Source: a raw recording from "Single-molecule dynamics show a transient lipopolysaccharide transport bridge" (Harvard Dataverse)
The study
The authors label one subunit at a time of the machine that carries LPS from the inner to the outer membrane (LptA, B, C, D or E) in bacteria, inferred to be live Escherichia coli, and film the spots by TIRF, which lights only the cell side next to the coverslip.

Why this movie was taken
It is one of several recordings of LptB with an LPS-synthesis (LpxC) inhibitor, collected alongside untreated controls. Treatment and subunit are inferred from file names; compound, dose and duration are unknown. Grey: labelled LptB, the cytoplasmic ATPase of the inner-membrane complex. Cell outlines are not shown. 150 frames, 0.5 s apart (0 to 74.8 s), the start of a 200 s recording at the slower frame rate used for spot lifetimes. No stimulus during filming. Spot-rich 30.7 µm crop, 0.080 µm per pixel, lightly smoothed, static background subtracted, fixed contrast with the brightest objects saturated, no bleach or drift correction. Spots can vanish by bleaching, blinking or leaving the lit zone; some may be dye on the glass. Brightness and spot counts are not comparable between movies.

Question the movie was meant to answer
How long do LptB spots persist in place when LPS synthesis is inhibited, compared with untreated cells?

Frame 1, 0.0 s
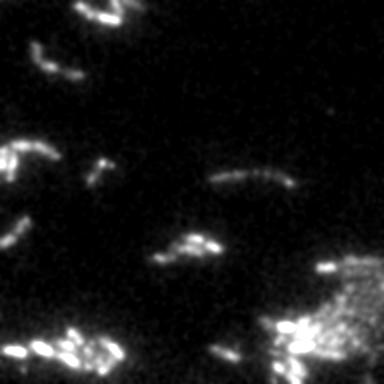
LptB is the ATPase that powers LPS export. In work elsewhere, two LptB subunits sit on the cytoplasmic face of LptFG, and their ATP cycle pulls LPS from the inner membrane and pushes it through LptC and along a periplasmic LptA bridge to LptDE in the outer membrane. An LptB locked into a complete bridge should stay almost still, because its outer-membrane anchor barely moves, whereas LptB in an unbridged inner-membrane complex should diffuse and blur over a half-second interval. LpxC carries out the committed step of LPS synthesis, so inhibiting it starves the machine of cargo. The movie asks how long LptB then stays in place.

At the start, labelled LptB is too dense in most cells to resolve as single complexes. It fills short rods about 1–2 µm long, some apparently joined end to end in curved chains, as expected if the signal traces bacterial bodies. Cells differ widely in signal, from saturated rods to a faint, beaded arc about 7 µm long, probably reflecting unequal labelling or contact with the lit zone. The large granular patch could be crowded cells or material on the glass. One frame cannot separate anchored from mobile LptB, nor show a drug effect.

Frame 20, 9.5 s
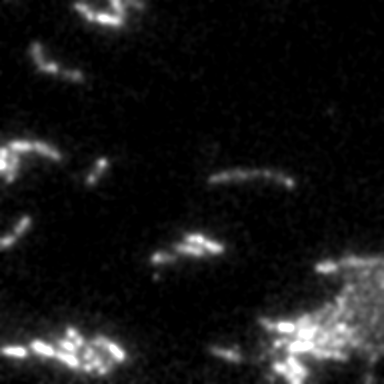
LptB redistributes within cells that stay put, so the cells' own movement does not explain the change over these 9.5 s. The clearest mobile signal is in the short cell trailing the central group, where the brightest LptB shifts by about 0.5–1 µm between one end and the other within 1–2 s, as expected for unbridged complexes diffusing in the inner membrane. In the faint, curved cell or chain, by contrast, the bright spot near one end keeps its place throughout and the weaker beading mostly flickers where it is. This fits a held LptB subset, although overlapping molecules and noise could also reshuffle signal.

Beside one end of the small isolated cell, a distinct spot holds its position through 6.5 s, then fades over about 1.5–2 s and is gone by 8.5–9 s. It lies some 0.8 µm to the side of the cell's axis, so it may be dye on the glass rather than LptB letting go of a bridge. Another spot appears by 0.5 s below the central group and is still there at 9.5 s; lying about 1.3 µm from the nearest labelled cell, it is probably dye on the glass too.

Many of the brightest cells dim gradually, probably from bleaching, which would shorten apparent dwell times. Any inhibitor effect still needs the untreated comparison.

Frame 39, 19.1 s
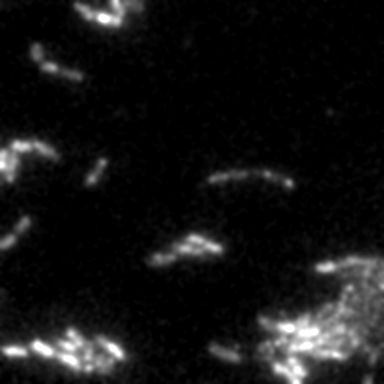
LptB signal keeps turning over at fixed sites, but one event argues that a vanished spot does not always mean a bridge has let go. A spot is back beside the same end of the small isolated cell at 10.5–11.0 s, in the same place and at the same brightness as before, persists through 15.1 s and is gone by 16.1 s. The same molecule blinking is the simplest reading; because the spot lies to the side of the cell's axis, dye on the glass is more likely than a second LptB being captured. Inside that cell, signal at the same end falls by about a third between 13 and 15 s, probably as some labels bleach or leave.

In the faint curved cell or chain, the end spot has now held for the full 19 s, longer than expected for freely diffusing LptB. It fits anchored complexes, or a cluster whose members exchange. The off-cell spot below the central group disappears in a single step at about 13 s, probably one dye on the glass bleaching or detaching.

A saturated, sharp-edged rod almost 2 µm long near the upper cells exists only in the single frame at 17.6 s, with nothing at that place half a second earlier or later. A cell would hardly arrive, hold still and leave so fast, so it is probably a detector hit or a passing particle and says nothing about LptB.

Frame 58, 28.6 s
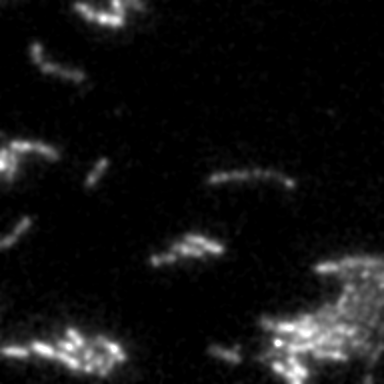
LptB signal switches off and on at one site while it stays at others, so persistence varies from place to place. At one end of the small isolated cell, signal falls in a single half-second step at about 21 s and returns in a single step at 27.6 s, in the same place and by nearly the same amount. Such equal steps are what one or a few dyes would give: a dark spell of about 6.5 s in one held LptB would do it, though release followed by capture of another LptB at the same site would look alike. In the faint curved cell or chain, the end spot stays put, now for nearly 29 s, and an inner spot about 2 µm away flares at about 19 and 22 s but never leaves its site. In the angled cell or chain below the upper cells, the mid-body spot that had been brightest since the start fades gradually and no longer stands out by about 27 s, as expected if several labels there bleach or leave one by one.

At the edge of the large patch, where weaker signal had flickered, one compact spot brightens between 23.1 and 25 s and stays in place to 28.6 s. A rise over one to two seconds at an already labelled site is weak evidence for bridge assembly; labels gathering, or a labelled particle settling, are possible.

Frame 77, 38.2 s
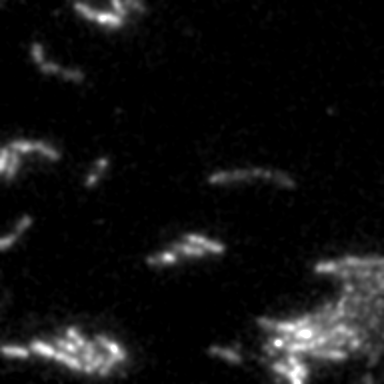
LptB signal has now left a long-held site. In the faint curved cell or chain, the end spot that had stayed put since the start drops to its surroundings between 29.1 and 29.6 s, and that end stays dim to 38.2 s. So sharp a loss weakens the earlier idea of a cluster steadily exchanging members, which should fade piecemeal; it fits one or a few labels bleaching, or an anchored LptB letting go. Because the spot was present from the start, 29 s is only a minimum dwell. Two weaker spots farther along the same cell or chain keep their places.

Elsewhere LptB signal appears. In the short cell trailing the central group, whose signal had been shifting about, a spot settles near the inner end from about 31 s and brightens to 38.2 s; the outer end, about 1.3 µm away, brightens too from 33 to 37 s and only then fades. The inner spot came first and no travel links the two, so it is not simply the outer LptB relocating, and capture of other LptB is possible. The large patch gains a saturated spot by 36.6 s, too broad for a single dye, so probably clustered label in its crowded cells or an arriving particle. The compact spot at its edge persists.

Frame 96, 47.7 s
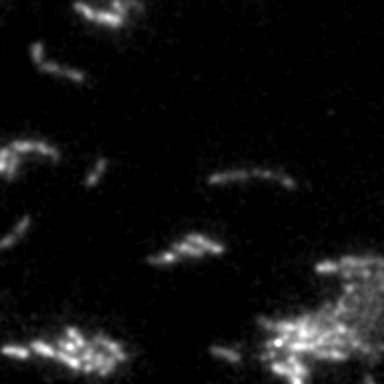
LptB sites are again being lost and refilled while the cells stay put. In the faint curved cell or chain, signal climbs back from about 46 s and makes a distinct spot by 47.7 s at the end that had dimmed at about 30 s, at roughly half its former strength. A gap of some 17 s is long for a single blink, so capture of another labelled LptB near that end is plausible, though dye recovery is possible and the spot has yet to show that it lasts. In the small isolated cell, LptB signal at one end, held since about 27.6 s, drops in a single half-second step at 45.7 s while the other end stays bright. A dwell of about 18 s ending in one step fits one or a few labels bleaching, or one LptB letting go.

LptB signal in the cell trailing the central group holds its site from about 31 to 47.7 s, fluctuating without lasting loss, so it is held rather than freely diffusing. In the large patch, the saturated spot merges into its surroundings by 40–41 s but flares again in the same place at 42.2 and 46.2 s, as does a neighbour about 1.2 µm away. Recurring flicker at fixed places fits crowded, fluctuating label better than a particle passing through or bridge assembly. The compact edge spot has now stayed put for about 24 s.

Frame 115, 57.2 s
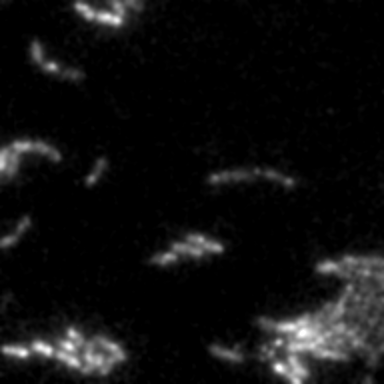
LptB signal at two long-held sites drops at almost the same time, while a refilled site holds. The compact spot at the edge of the large patch stays put through 56.7 s, about 33 s in all, then falls sharply by 57.2 s to a weak remnant in the same place. That partial loss supports the earlier reading of several labels rather than one LptB, with some bleaching or leaving. In the cell trailing the central group, the held spot first brightens at 48–49 s and its centre moves about 0.2 µm along the cell, as if a second labelled LptB joined beside the first; it then falls by about half at 56.7 s, after some 25 s. Bridge release and bleaching both remain possible.

In the faint curved cell or chain, the returned end spot persists to 57.2 s, so LptB there now looks held rather than briefly passing through. In the angled cell or chain below the upper cells, a distinct mid-body spot re-emerges from about 52 s and lasts through 57.2 s, in the same segment that was brightest early on. No travel to it is seen, which fits local LptB capture or dye recovery.

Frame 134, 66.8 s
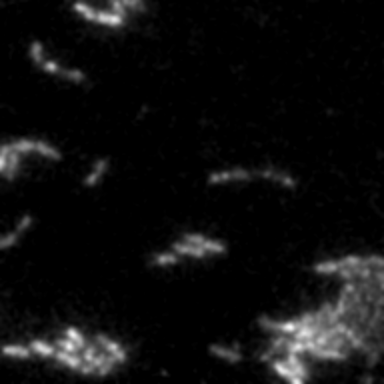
LptB signal is lost from the longest-held site followed here, while two refilled sites keep theirs. In the faint curved cell or chain, a weak but distinct mid-body spot that had been in place since the first frame vanishes between 61.7 and 62.2 s, leaving a dark gap. It had held for at least 62 s, and a one-step loss fits a single label, or very few, bleaching or an anchored LptB letting go. A neighbouring spot about 1 µm away stays.

In the angled cell or chain below the upper cells, the mid-body spot keeps its place from 54.2 to 66.8 s, and in the faint curved one the returned end spot has now lasted about 19 s. Both fit LptB in an immobile, possibly bridged complex, but both are still present, so these are minimum dwells.

Another spot, about 1.6 µm outside the arched chain, appears at about 59 s, stays put through 65.3 s and is gone by 66.8 s. Lying off any labelled cell, it is probably dye on the glass, showing that a dwell of several seconds alone does not prove bridge binding.

In the large patch, the brightest site dims by 60.2 s, recovers at 63.8 s and fades again, while the edge spot flares at 63.8–65.3 s. Such flicker fits crowded labels or blinking better than bridge turnover.

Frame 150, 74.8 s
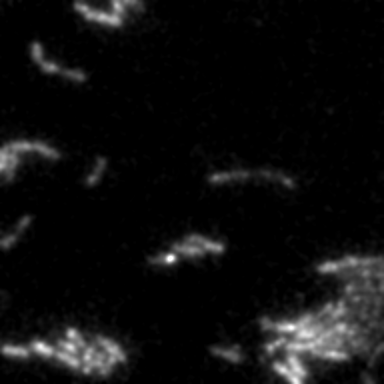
LptB signal concentrates at one site while sites held elsewhere persist. In the cell trailing the central group, signal moves about along the cell until about 68 s, then a compact spot jumps up at 70.3–70.8 s at the site held earlier, stays in place, and jumps again at 73.8 s to saturation while the rest of the cell stays dim. This fits held LptB, and two jumps suggest more than one label, whether several complexes gathering, dyes recovering or a labelled particle settling, rather than one newly bridged complex.

In the angled cell or chain, the mid-body spot brightens to about 69 s, drops by about a quarter in one step at 69.8 s, and is still the brightest point of that chain at 74.8 s, now at least 20 s after it became distinct. The partial step fits one of several labels bleaching or leaving while the others stay held. In the faint curved one, the end spot is still in place, and an inner spot flares from 70.3 to 73.3 s at a site it has kept, then dims, again without visible travel.

At the large patch's edge, a spot flares at 70.8 s and weakens by 72.3 s, more like blinking or a passing particle than stable binding. LptB can therefore persist for tens of seconds under LpxC inhibition, but only the untreated and bleaching controls can show whether dwell times changed.

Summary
LptB is the ATPase that, in work elsewhere, powers LPS extraction from the inner membrane. A complete Lpt bridge should hold it almost still, whereas unbridged complexes should diffuse. Here cells stayed put for 74.8 s while LptB signal inside them changed. Most cells held too much label to resolve single complexes, but some sites could be followed. In the faint curved cell or chain, an end spot lasted from 0 s to about 29.5 s and was back from about 47 s to the end, while a weaker mid-body spot lasted from 0 s until one step down at 62 s. In the small isolated cell, signal at one end stepped off at 21 s, on at 27.6 s and off at 45.7 s. In the angled cell or chain, a mid-body spot faded by about 27 s and was back from about 52 s to the end. In the trailing cell, signal shifted about at first, was held from about 31 to 56 s, and jumped up again from about 70 s. Much of the brightest signal faded throughout, probably by bleaching. Held LptB is therefore likely, but bridge assembly and release were not seen directly.

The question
The movie answers this only partly. With the LPS-synthesis inhibitor inferred to be present, some LptB signal stays in place for about 18 to 62 s: the curved cell's mid-body spot (at least 62 s) and end spot (at least 29 s, both there from the start), the trailing cell's spot (about 31–56 s), the isolated cell's end (27.6–45.7 s) and the angled cell's mid-body spot (at least 20 s). Briefer spots also occur. These are conspicuous examples, not a lifetime distribution, and may contain several labels. Two untreated movies also contain spots held beyond 19 s, and a crude automatic count gives a median of about 2–2.5 s with and without inhibitor among spots seen for at least 1.5 s, so long holds are not peculiar to treatment. Label density differs between the movies, bleaching shortens dwells, and crowding and dye on the glass can mimic long ones. Whether inhibition shortens, lengthens or leaves unchanged LptB dwell therefore remains open without a bleaching control and proper single-molecule tracking.

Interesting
First, LptB signal returns to nearly the same place, within about 0.2 µm, at the curved cell's end, in the trailing cell and at the isolated cell's end, where the off, on and off steps are almost equal. Dye recovery explains equal steps most simply; capture at a stable LptDE site is the alternative, though elsewhere blocking LpxC causes LptA and LptD to be degraded (PMC8727689). I have good confidence in the recurrence and low confidence in its cause. Two-colour imaging with LptD, plus fixed cells to measure blinking, would test it.

Second, the trailing cell's last spot reaches saturation in two jumps, near 70.5 and 73.8 s. Several LptB complexes may gather, perhaps when cargo is scarce, but recovering dyes or a labelled particle could do the same. Confidence in clustering is low. Counting bleaching steps and filming a transport-dead LptB, with and without inhibitor, would help.

Third, a faint spot far from any labelled cell, beyond the curved cell, stays in place all through, at about half strength after 30 s. It is probably label on the glass, so immobility for a minute need not mean bridge binding. Confidence is moderate; cell-free coverslips and membrane-outlined cells would measure this background.

